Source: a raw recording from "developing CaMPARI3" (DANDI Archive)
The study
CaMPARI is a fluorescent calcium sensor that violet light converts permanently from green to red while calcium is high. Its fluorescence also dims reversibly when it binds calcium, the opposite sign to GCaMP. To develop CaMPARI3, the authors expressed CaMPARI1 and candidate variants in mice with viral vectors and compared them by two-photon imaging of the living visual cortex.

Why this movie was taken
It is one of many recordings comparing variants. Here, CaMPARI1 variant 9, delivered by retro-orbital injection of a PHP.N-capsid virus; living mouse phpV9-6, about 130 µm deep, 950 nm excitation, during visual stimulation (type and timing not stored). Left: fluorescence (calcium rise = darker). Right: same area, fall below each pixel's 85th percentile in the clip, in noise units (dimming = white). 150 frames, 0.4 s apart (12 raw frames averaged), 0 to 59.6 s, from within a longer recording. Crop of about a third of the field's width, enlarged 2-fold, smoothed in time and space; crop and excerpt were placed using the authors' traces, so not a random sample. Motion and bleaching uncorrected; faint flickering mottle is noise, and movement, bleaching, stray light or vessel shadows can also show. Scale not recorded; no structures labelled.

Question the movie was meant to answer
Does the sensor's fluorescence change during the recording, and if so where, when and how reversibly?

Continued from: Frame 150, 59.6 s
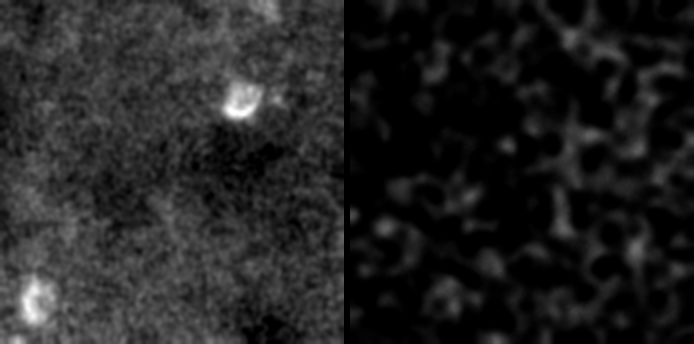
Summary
CaMPARI1 variant 9 fills the cytoplasm of two probable neuronal somata and the dendrites and axons around them. Spiking admits calcium, which binds the sensor and dims it; pumps and exchangers then clear the calcium and brightness returns. Both cells began near apparent resting calcium. From about 9 s, neuropil above the lower neuron and left of the upper one lost fluorescence. This loss was deepest there at about 14.4 s, then travelled across the upper field, reaching its deepest around the upper neuron at 19 to 20 s and on the far side at about 20 to 22 s, and cleared by about 25 s. The upper soma dimmed as the patch passed: it was more than half dimmed from about 17.6 to 23.2 s, deepest at 20.4 to 20.8 s, and recovered by 25.6 s. Afterwards both cells stayed quiet to 59.6 s. A small neuropil patch above the upper neuron dimmed repeatedly from about 43 s, and the whole field dimmed by about 1% near 53 s. The lower neuron lay outside the moving patch and never clearly dipped. Neither soma moved sideways or changed outline beyond noise.

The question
Yes, fluorescence changes. A broad patch of neuropil dims and recovers as it crosses the field from about 9 to 25 s (frames at 14.4, 16.0 and 20.4 s), and the upper soma dims by about 10% of recorded brightness near 20.4 s. Both losses are reversible, as the weak maps at 34.8 s show, so bleaching is not their main cause. The movie does not establish that either reports calcium. The soma's loss keeps time with its surrounding neuropil, and its brightness above those surroundings falls by about a sixth, as does the contrast of the fixed neuropil texture nearby. A shadow passing over both, from vessels or something else in the light path, explains this most simply. Vessel changes are known to dim even a calcium-insensitive protein in two-photon recordings of mouse cortex (PMC12119086). A small calcium rise in the soma is not excluded. In another mouse with this variant, by contrast, one cell dimmed by over 20% while the neuropil round it stayed nearly level, as a local calcium signal should. Without stimulus times, nothing here can be called a visual response.

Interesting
1. The dimming moved across most of the field in about 6 to 7 s. A moving shadow fits the equal fractional loss in soma and neuropil; a slow wave of calcium in neuropil is possible but would have to dim the cell by the same fraction. Confidence in one shared cause is fairly high; in its identity, low. Test: label the vessels, image a calcium-blind protein together with the sensor, and check the light path.

2. The upper soma's loss was uneven, starting in its upper half and ending last on parts of its left and upper right. Calcium should fill a small soma evenly, while a simple moving edge should clear the left side first. An uneven shadow, slight tilt or a small calcium contribution could explain it. Confidence in a calcium contribution is low. Test: divide out a calcium-insensitive marker, and record spikes from the cell.

3. A small patch of neuropil above the upper neuron dimmed by about 5% near 44, 48.5, 53 to 55 and 59 s, without either soma dimming. It could be local calcium entry into processes or drift at a brighter spot. Confidence that it is more than noise is moderate; that it is calcium, low. Test: repeat timed stimuli and register the tissue in three dimensions.

